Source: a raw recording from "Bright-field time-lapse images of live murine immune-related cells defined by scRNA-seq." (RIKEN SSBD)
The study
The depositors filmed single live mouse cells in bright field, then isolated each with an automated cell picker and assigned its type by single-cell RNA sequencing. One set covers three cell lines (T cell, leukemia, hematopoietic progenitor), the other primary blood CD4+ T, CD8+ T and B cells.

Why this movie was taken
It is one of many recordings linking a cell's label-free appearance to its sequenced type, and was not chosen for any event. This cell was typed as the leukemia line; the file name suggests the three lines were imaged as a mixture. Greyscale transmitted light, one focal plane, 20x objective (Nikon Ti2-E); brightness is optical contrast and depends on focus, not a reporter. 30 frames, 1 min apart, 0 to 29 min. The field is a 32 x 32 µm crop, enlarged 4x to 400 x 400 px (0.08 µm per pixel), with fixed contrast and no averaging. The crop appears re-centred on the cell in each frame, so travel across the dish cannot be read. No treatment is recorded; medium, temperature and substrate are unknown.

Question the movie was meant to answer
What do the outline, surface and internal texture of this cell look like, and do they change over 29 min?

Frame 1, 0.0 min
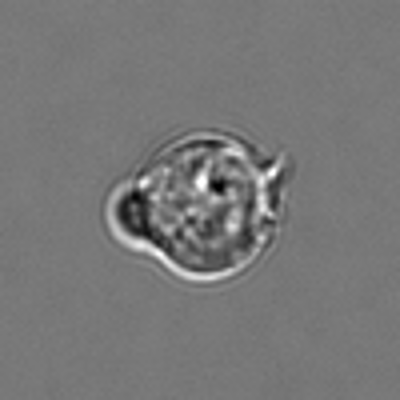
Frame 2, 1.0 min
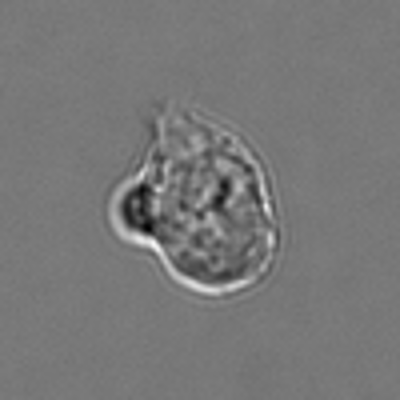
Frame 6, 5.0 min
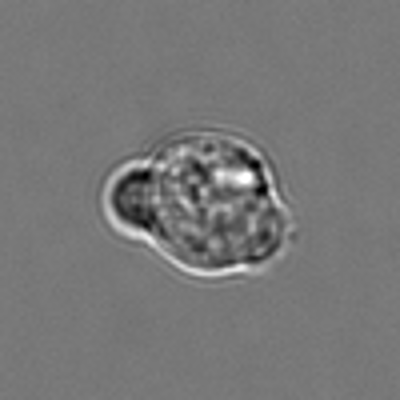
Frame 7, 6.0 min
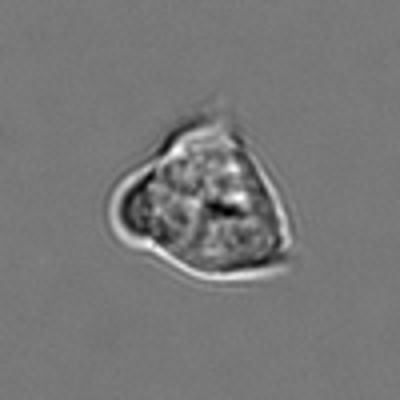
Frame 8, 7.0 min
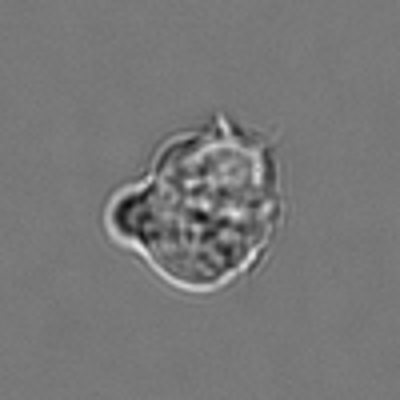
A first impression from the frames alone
Heading follows the persistent rear dome, not the ruffles, which turn over every minute. The dome keeps nearly the same orientation in all 30 frames. Protrusions meanwhile appear at the front, on both flanks and even beside the dome (1, 18, 20 and 28 min). Tracking in the notes against the background texture gives a nearly straight path with the dome trailing at every step. The 28 min step is one of the longest although the visible ruffles lie to the side, and at 24 min a frayed front fringe gives almost no advance. A uropod-like rear is known in leukocytes. The less ordinary point is a straight course with no stable leading edge. Inference: polarity may be held by the rear (contractility, cortical flow, rear adhesion), with ruffles mainly exploring or taking up fluid. Directed drift of a passively oriented cell is not fully excluded in a re-centred crop.

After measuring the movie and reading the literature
Leukemia cell crawls straight behind changing ruffles
One mouse leukemia cell moved about 63 micrometres in a nearly straight line with the same smooth knob behind it in every frame, while the ruffles on the rest of its edge shifted from minute to minute; neither knob nor ruffles predicted its small changes of direction, so the film cannot say which end steers.

What this film cannot show comes first. Which end steers is undecided: the dome's minute-to-minute angle does not predict heading (26.0 against 25.3 degrees for shuffled axes, 29 steps), ruffles do not either (59 against 53, 23 steps), and the tests are weak, with power 0.62 for full rear steering and 0.43 for a moderate ruffle effect. A drift control in the same field and molecular markers are missing and cannot be supplied here.

What is seen, in one cell, is clear. The crop is re-centred, but faint texture outside the cell shifts cleanly in 29 of 29 successive pairs, giving a 70 um path, 63 um net, and no backward step. A smooth bright-rimmed dome lies on the trailing side in 30 of 30 frames, its axis varying by 11 degrees. The main protrusion changes by 75 degrees per minute, as much as in shuffled order, although rim brightness is partly kept (correlation 0.49). Averaged over frames the protrusions point straight ahead, so the front is fluctuating rather than absent. A constant direction predicts steps slightly better than the dome.

Among five other movies, a knob trails a travelling cell in two; three cells have no such knob. In the turning sister leukemia cell protrusions beat shuffled ones (26 against 36 degrees, p 0.038, 19 steps) but not the knob axis (25). I first read that cell as a knob towed behind its turns. A check overturned this: tracking the body suggests the knob lags (19 of 26 steps), tracking the knob suggests the opposite, and the midpoint or unshared positions show nothing; jitter alone can produce much of the towing correlation.

Could handling of the data have made the result? Body, centroid and dome tracks agree to within 0.5 um net, so re-centring did not create the travel. No frames were averaged or projected, and 4x enlargement adds no motion. But the texture moves by near-whole pixels, so it is probably camera-fixed, and drift is bounded only by cells in other plates (0.8 and 2.3 um net). Sampling at 1 min can hide fast steering by ruffles, and one focal plane hides those above or below.

A stable uropod behind a ruffling front is described in migrating T cells, and a stable rear is tied to persistence in neutrophil-like and T-leukemia cells. The record mentions none of this. I read the film as an ordinary example of leukocyte-type crawling; that the dome is a uropod is inferred from shape. Frames every 5-10 s of turning cells, uncropped, with inert particles and a myosin or ezrin marker, would decide.

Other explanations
(a) The rear sets the heading, about 20%. FOR: stable axis; no detectable link of ruffles to heading in this cell (rho -0.16, p 0.46, n 23). AGAINST: axis does not predict heading (rho -0.04, p 0.84, n 29; 3-5 min smoothing p 0.4-0.7). Power is limited: 0.62 to see full axis steering; 0.43 to see a protrusion effect of r 0.4, so neither null is strong.
(b) The front steers, about 50%, compatible with the best explanation. FOR: in plate3_5 protrusions beat shuffled ones (p 0.038; rho 0.44, p 0.06, n 19), but do no better than the knob axis on the same steps (26 against 25 deg). AGAINST: null in the main movie (59 against 53 deg shuffled), where the one nominal lateral correlation has the opposite sign (rho -0.42, p 0.025, many tests).
(c) Passive drift, with or without orientation, about 7%. FOR: a constant direction is the best predictor; texture is camera-locked; no same-field control. AGAINST: step length varies six-fold; two nearly stationary cells in other plates net 0.8 and 2.3 um.
(d) Re-centring or segmentation artefact, under 3%: body, centroid and dome tracks give net 63.7, 63.4 and 63.9 um.

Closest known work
Nearest opened: PMC2276041 (passages): migrating T cells with hand-mirror shape, a highly dynamic ruffling leading edge and a uropod 3-5 um long. Same: morphology and trailing rear. Differs: 3-D collagen, T cells. 
PMC8595366 (passages): HL60 cells; a strong myosin II rear limits reorientation; polarized neutrophils often U-turn by steering the original front. Same: stable rear with persistent direction. Differs: channels, optogenetics, reporters. It cites Prentice-Mott 2016 on directional memory (not opened). 
PMC2808253 (passages): CCRF-CEM cells; losing a stable uropod reduces persistence. Differs: human line, CXCL12, drugs. 
PMC10553818 (passages): local PI3K at a lateral edge turns HL-60 cells; backs are less sensitive. 
PMC5863766, PMC4328143: abstracts only. 
Left as new: only another label-free example, in one mouse leukemia cell.

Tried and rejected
(1) WITHDRAWN from my first draft: that the sister cell's knob lags its turns. Body track: axis fits better at step end, 19/26 (25.3 to 16.0 deg). Dome track: the reverse, end better in only 9/26 (15.6 to 20.8). Midpoint: 14/26, difference 2.8 (CI -2.8 to 8.3). With no shared positions: 10/19 (CI -8 to 16). The towing correlation (rho 0.72, permutation p 0.0003) shares positions with what it predicts; a simulation in which the axis sets the heading, with 2-3 px centre jitter, gives 0.58-0.70. Offset against rotation 2 min later is negative (rho -0.49, p 0.033, n 19). No lead or lag is shown. (2) In the main movie the dome track fits slightly better at step start (27.5 against 30.8 deg, CI includes 0), other tracks no difference. (3) Next turn against axis minus current heading, rho 0.47, p 0.011: shared term. (4) Dome step direction against axis, rho 0.38, p 0.044: dome position enters both, many tests. (5) Background mosaics did not match between movies. (6) plate3_5 registration breaks into 4 pieces; only within-piece steps used. (7) Dark-blob tail detection failed in plate8_37; shape axis used.

